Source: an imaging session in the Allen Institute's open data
# Cells that fire when the stripes go away: suppression in upper layer 2/3 of mouse visual cortex

Drifting stripes are the standard way to make visual cortex fire. In the sparse set of neurons labelled in this mouse, their average effect was the opposite. When a high-contrast grating appeared, the active cells near the top of layer 2/3 of primary visual cortex lost five-sixths of their activity, and they resumed when it vanished. None of 100 different gratings brought this upper population up to the level it reached between gratings.

The silence had structure. It took in more of the cells at the top of the layer than about 120 µm further down. Many cells could be switched off by a small patch of stripes in one particular part of the visual field. And when the cells resumed firing, they carried a trace of the grating that had just silenced them.

## The circuit and the experiment

Layer 2/3 of primary visual cortex (V1) receives visual signals from layer 4 and the thalamus, combines them with local inhibition and feedback, and passes the result to other cortical areas. Its excitatory neurons usually fire sparsely, each for a narrow range of patterns in a small region of space, its receptive field.

Here the calcium indicator GCaMP6f was targeted to upper-layer excitatory neurons (the Cux2 line) in a 104-day-old female mouse. A two-photon microscope followed four sites in V1 for 68 minutes, each at an upper depth (130–140 µm) and a lower depth (240–266 µm, approaching layer 4), at 9.5 frames per second. The mouse was head-fixed on a wheel and had no task. For ten minutes, small grating patches appeared for a quarter of a second each at 81 positions. Then came 1,500 large gratings at 80% contrast, covering four orientations (each drifting one way only), five stripe widths and five drift rates. Each lasted 1 s and was followed by a 1.25 s gap, presumably a grey screen.

This account concerns the 149 cells with clear calcium transients, 61 upper and 88 lower. A transient is a sharp rise in fluorescence that probably marks a burst of spikes, so the rates below are far lower than spike rates. Labelling was very sparse. Each 400 µm-wide field, which would hold hundreds of neurons, showed only about 10–30 active cells against a dark background. All fractions refer to these labelled, active cells, which need not be typical of the layer.

## Gratings switch off the busiest cells

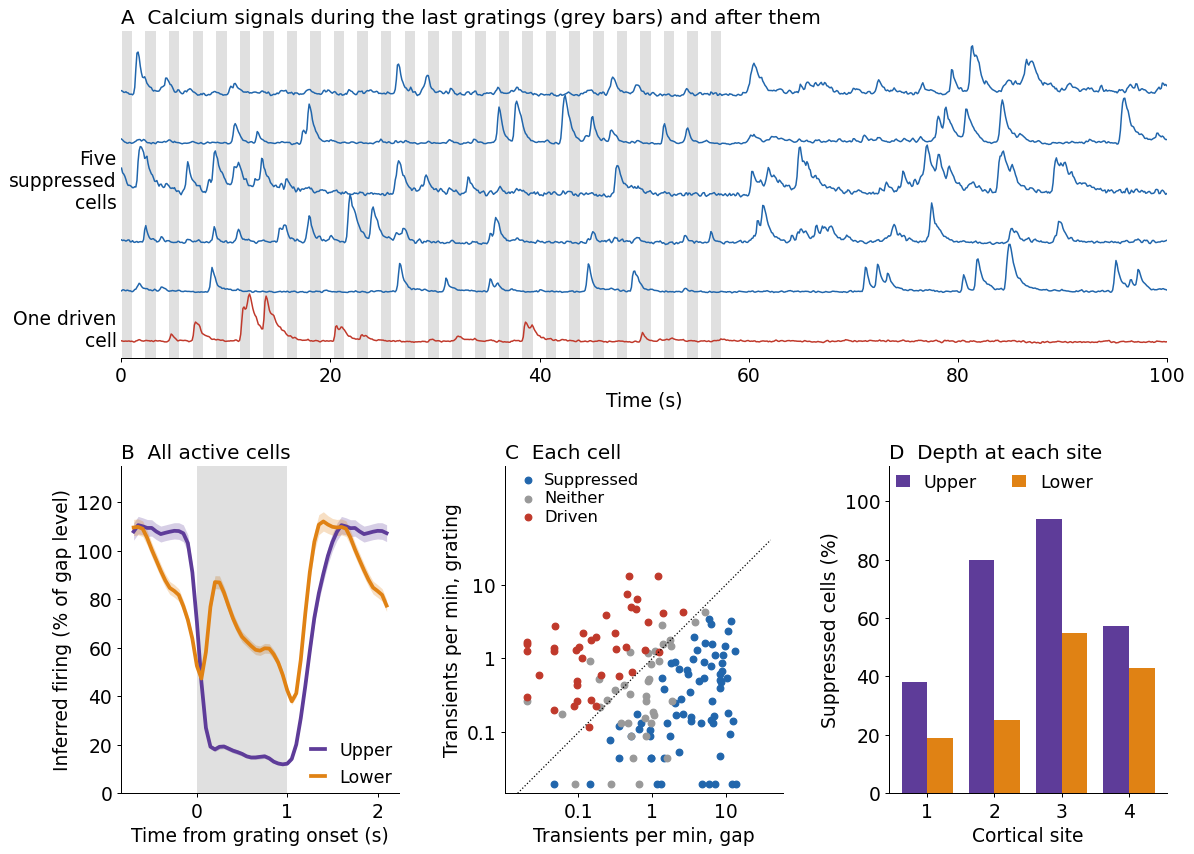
Averaged over all gratings, 71 cells (48%) were suppressed, 40 (27%) were driven and 38 showed no net change. Suppressed cells fell from 4.9 transients per minute in the gaps to 0.57 during gratings, a drop of 88%. Driven cells rose from 0.37 to 2.4. Because the suppressed cells were both more numerous and more active, the whole population fell from 2.7 to 1.1.

The switch was fast. Suppression began about 0.05 s after the grating appeared, was complete within about 0.15 s and lasted as long as the grating. Activity was halfway back about 0.25 s after the grating ended. Firing inferred from calcium is blurred by about one frame, which is why the steep fall in panel B begins slightly early.

A clock error could make ordinary responses look like this, but driven cells peaked 0.2 s after onset and information about each grating appeared only once it was on the screen. Nor did the effect come from the surrounding mesh of axons and dendrites, the neuropil. All 71 cells dimmed in their uncorrected fluorescence, typically about eight times as much as their surroundings. All 64 cells picked as clearly suppressed on half of the trials were also suppressed on the other half.

An average can hide a preference. Tested on separate trials with their own best grating, nearly half of all active cells fired at more than twice their gap rate, including 14 of the 71 suppressed cells. But 43 suppressed cells stayed below their gap rate even then.

This much suppression is unusual. Millman and colleagues (2020, eLife) found that high-contrast gratings commonly suppress VIP interneurons but rarely suppress excitatory cells, including those of the Cux2 line. They did find that layer 2/3 excitatory cells often prefer low contrast, and that somatostatin interneurons respond at high contrast. The cells here are taken to be excitatory from the genetic targeting alone, and the sparse label may have favoured an unusual subset. The likely mechanism is that a strong grating recruits more inhibition than excitation, and that this becomes visible in cells with ongoing activity to lose. Some of the cells might respond well to faint gratings or to the opposite drift directions, which were not shown.

## The top of the layer is silenced most

Suppressed cells made up 64% of the upper population and 36% of the lower one. Driven cells made up 13% and 36%. The upper plane had the larger share of suppressed cells at all four sites, although that share ranged from 38% to 94% (panel D above). Depth mainly changed the mix of cells, since those that were suppressed lost a similar part of their activity, 91% above and 86% below.

During gratings, total activity fell by 83% at the upper depth and by 32% at the lower depth. The upper planes behaved alike, each losing about 80–90%. The lower planes did not: activity doubled at one site and fell by about 80% at another.

The depth difference survives a looser choice of cells. Among all 283 cell-sized outlines, including those without clear transients, 47% were suppressed above and 31% below. Most of the added outlines were barely brighter than their surroundings, however, so they say little about quiet neurons.

The gap activity could be a steady discharge that gratings interrupt, or a rebound that gratings cause. The minute after the last grating, when the screen was presumably still grey, helps to separate these. Upper suppressed cells as a group kept firing throughout it, at 9.4 transients per minute, compared with 5.2 in the preceding gaps, and just over half of them exceeded their gap rate. They had also fired at 5.9 during a ten-second pause before the first large grating. They need no rebound to be active. Lower suppressed cells kept firing too, at 3.9 against 5.5 in the gaps, a dip within their usual minute-to-minute variation. Their gap activity peaked early and then declined, so part of it may be a response to the grating's end.

O'Herron and colleagues (2020, eNeuro) showed in anaesthetised mice that the fraction of grating-responsive neurons nearly doubles from the top of layer 2 down to layer 4. This session suggests that, in an awake animal, some of the superficial cells that seem not to respond are in fact pushed below their resting activity. A plausible cause is that deeper cells receive more direct visual excitation to set against inhibition that reaches both depths.

## Suppression has its own receptive fields

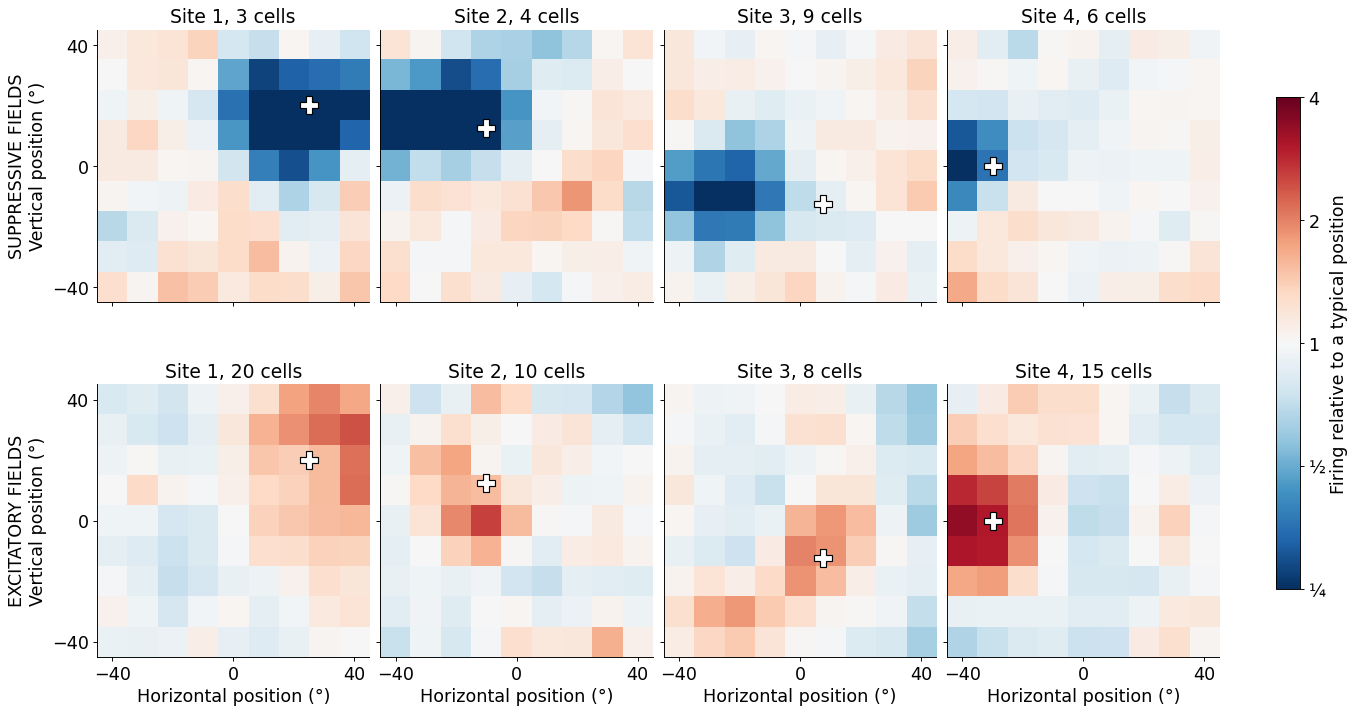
A screen full of stripes might silence cortex through some global change, such as a shift in alertness. The small patches show that a local stimulus can be enough. Of the 149 cells, 53 had a conventional excitatory receptive field. Another 22 had a suppressive field: they fired while patches appeared elsewhere and stopped when a patch landed in one region. Twenty of these 22 were also suppressed by large gratings, and 16 lay at the upper depth. Suppressive fields made up about half of all fields found above (16 of 33) and one in seven below (6 of 42).

The tendency extended beyond these clearest cases. In the 39 upper suppressed cells, a patch in the cell's most suppressive region cut activity from 4.3 to 1.1 transients per minute, with the region located on separate trials. More than three-quarters of the 39 changed in this direction, in uncorrected fluorescence as well.

The suppressive fields followed the cortical map of visual space. In the figure, crosses mark the median centre of the excitatory fields at each site. At three sites the suppressive fields were centred within 5–11° of that point. Site 3 was an exception, with a 28° offset and only eight scattered excitatory fields to compare against. Overall, a suppressive field lay a median of 14° from its own site's excitatory centre and 36° from those of the other sites.

Suppressive fields were broad, about 38° across at half depth. Excitatory fields were typically about 14°, the narrowest width the estimate allowed. The contrast may be exaggerated, since a firing threshold sharpens peaks and a floor at zero widens troughs.

For these cells, then, stripes in the part of space that excites their neighbours are enough to stop firing. A plausible source is local interneurons that pool input over a wide area. Somatostatin cells are known to do this and to produce surround suppression, the weakening of a response as a stimulus grows (Adesnik and colleagues, 2012, Nature). They prefer large stimuli, though, so other interneurons may matter more for small patches. Classical surround suppression may explain a different subset here: 19 of the 71 suppressed cells were excited by a small patch somewhere. Large gratings may therefore silence cells by more than one route.

## The most suppressive gratings barely excite the driven cells

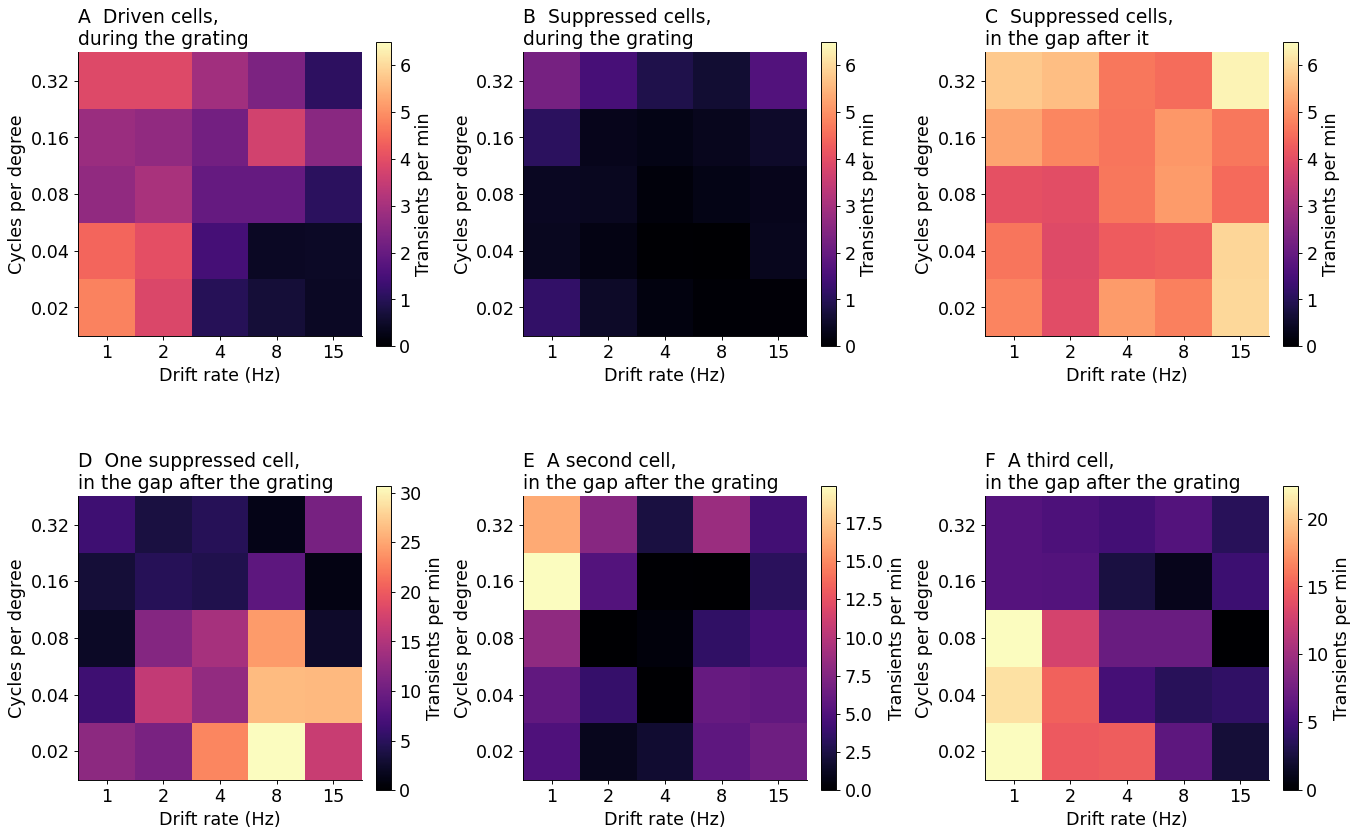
The driven cells were conventional V1 neurons. Of the 40, 36 were selective for orientation, and the typical cell exceeded half of its peak response for only 3 of the 100 gratings. Twenty-six preferred slow drift of 1–2 Hz and another 11 preferred 8 Hz. Their joint activity identified the orientation on 71% of held-out trials, against 25% by chance. The more numerous suppressed cells managed 41%.

Suppression was much less selective. Pooled over the suppressed cells, activity was nearly identical for the four orientations, at 0.54–0.59 transients per minute. Stripe width and drift rate mattered more (panel B). The finest stripes, at 0.32 cycles per degree, left 1.4 transients per minute. Coarse, fast gratings, at 0.02–0.04 cycles per degree and 8–15 Hz, left 0.14, a fall of 97%.

If the driven cells silenced their neighbours by exciting interneurons, suppression should be deepest when they fire most. The data go against this. Coarse, fast gratings barely moved the driven cells, from 0.37 to 0.51 transients per minute (panel A). Across the 25 combinations of width and rate, the two groups tended to rise and fall together, with a rank correlation of +0.60. Suppression also began as early as the driven cells' own response.

These driven cells are therefore an unlikely source, although their many unlabelled neighbours could be tuned differently. One guess is feedforward inhibition, driven by layer 4 or thalamic neurons that follow fast motion. Another is that gratings withdraw a steady excitatory input. Calcium signals cannot tell added inhibition from lost excitation.

## The gap carries a trace of the preceding grating

As a population, suppressed cells resumed at roughly 4–6 transients per minute after any grating (panel C above). Individual cells were more particular. In 50 of the 71, gap activity depended on the width and drift rate of the stripes that had just disappeared. Panels D–F show three of the clearest examples. One fired most after coarse, fast gratings, one after fine, slow gratings and one after coarse, slow gratings. Only 6 of the 71 showed a comparable dependence on orientation.

These preferences were repeatable and specific to each cell. A cell's pattern correlated at 0.38 between separate sets of trials, but at only 0.04 with the patterns of other cells. It also bore little relation to the cell's own activity during the grating (0.09), so it was not just calcium left over from an earlier response.

The trace was weak, accounting for about 2% of a typical cell's trial-to-trial variance. Even so, the suppressed cells' gap activity identified which of the 25 combinations had been shown on 14% of held-out trials, against 4% by chance and 21% from their remaining activity during the grating. The figure was still 10% at 0.6–1 s after the grating ended. It was at chance before the grating and again by the following gap. Driven cells carried a trace too, with their sparse gap activity giving about 9%.

One possible explanation is adaptation. Each grating would briefly fatigue the inputs tuned to it, and each cell would recover according to its own mixture of excitatory and inhibitory inputs. Rebound from tuned inhibition or a retinal afterimage could also contribute. Nothing here shows that the mouse uses this information.

## Fidgeting scales activity but does not lift the suppression

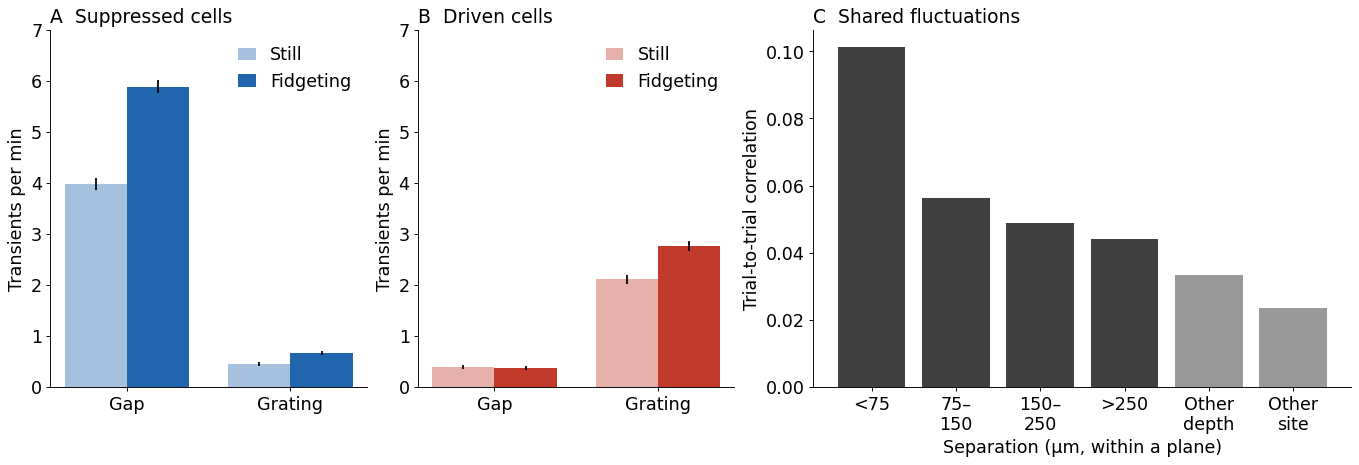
This mouse never ran for any sustained period. It rocked the wheel back and forth in 483 bouts with a median length of 0.35 s, and exceeded 1 cm/s only 4.5% of the time. Yet these small movements mattered: 85 of the 149 cells were more active around them and 11 were less active.

On trials with fidgeting, suppressed cells rose from 4.0 to 5.9 transients per minute in the gaps and from 0.45 to 0.66 during gratings. Both are increases of about half, so the grating removed 89% of the activity in either state. Driven cells rose from 2.1 to 2.8 during gratings and did not change in the gaps. Each group thus gained mainly in the period when it was already active. An artefact of brain motion should have added similar amounts in both periods.

Movement did not cause the suppression. The wheel moved equally during gratings and gaps, and 70 of the 71 cells were still suppressed on trials without movement. Slow change over the hour did not cause it either. Gap activity grew from 3.6 to 5.4 transients per minute between the first and last fifths of the grating series, and grew similarly on still trials, but the fraction removed by gratings stayed at 89%.

The probable mechanism is the rise in cortical gain that accompanies arousal, usually attributed to neuromodulators and disinhibition. The data include no pupil or eye measurements, so arousal, body movement and gaze shifts cannot be separated.

## Opposite cells are intermingled and fluctuate together

Within a plane, suppressed and driven cells formed no detectable clusters, though so few cells could reveal only strong clustering. Nearby cells did share their fluctuations from trial to trial (panel C above). With the average effect of each grating removed, the correlation was 0.10 for cells less than 75 µm apart and 0.044 beyond 250 µm. It was 0.033 between depths at one site and 0.024 between sites, against zero for shuffled trials. Accounting for wheel movement lowered each value by about 0.01 or less. Shared neuropil may inflate the shortest-range value, but no cell appeared to be duplicated across depths.

Suppressed and driven cells in the same plane were positively correlated (0.047), nearly as strongly as pairs of driven cells (0.051) or of suppressed cells (about 0.06). Despite their opposite responses to gratings, they showed no sign of competing from trial to trial. They probably share a widespread state signal plus some local input, with the sign of the visual response set cell by cell.

## What these cells might be for

This one session shows a group of cells, commonest at the top of layer 2/3, that are active by default and stop when a grating appears. Many become more active when the animal moves, and many can be stopped by a patch in their own part of visual space. Other work has described layer 2/3 neurons that are hyperpolarised by visual motion and excited by locomotion. They have been proposed to signal that expected visual motion is missing (Jordan and Keller, 2020, Neuron). Muzzu and Saleem (2021, Cell Reports) argued that ordinary tuning combined with a movement-related gain can produce such signals.

The cells here have the ingredients for either account. The proportional effect of fidgeting, and its presence in driven cells too, fit the simpler gain account. But the screen never depended on the mouse's movements, so prediction was not tested. Whether such strong suppression is typical, or reflects this largely stationary animal and its sparse labelling, needs other mice. In this one, the most active labelled cells at the top of layer 2/3 signalled a grating by falling silent.

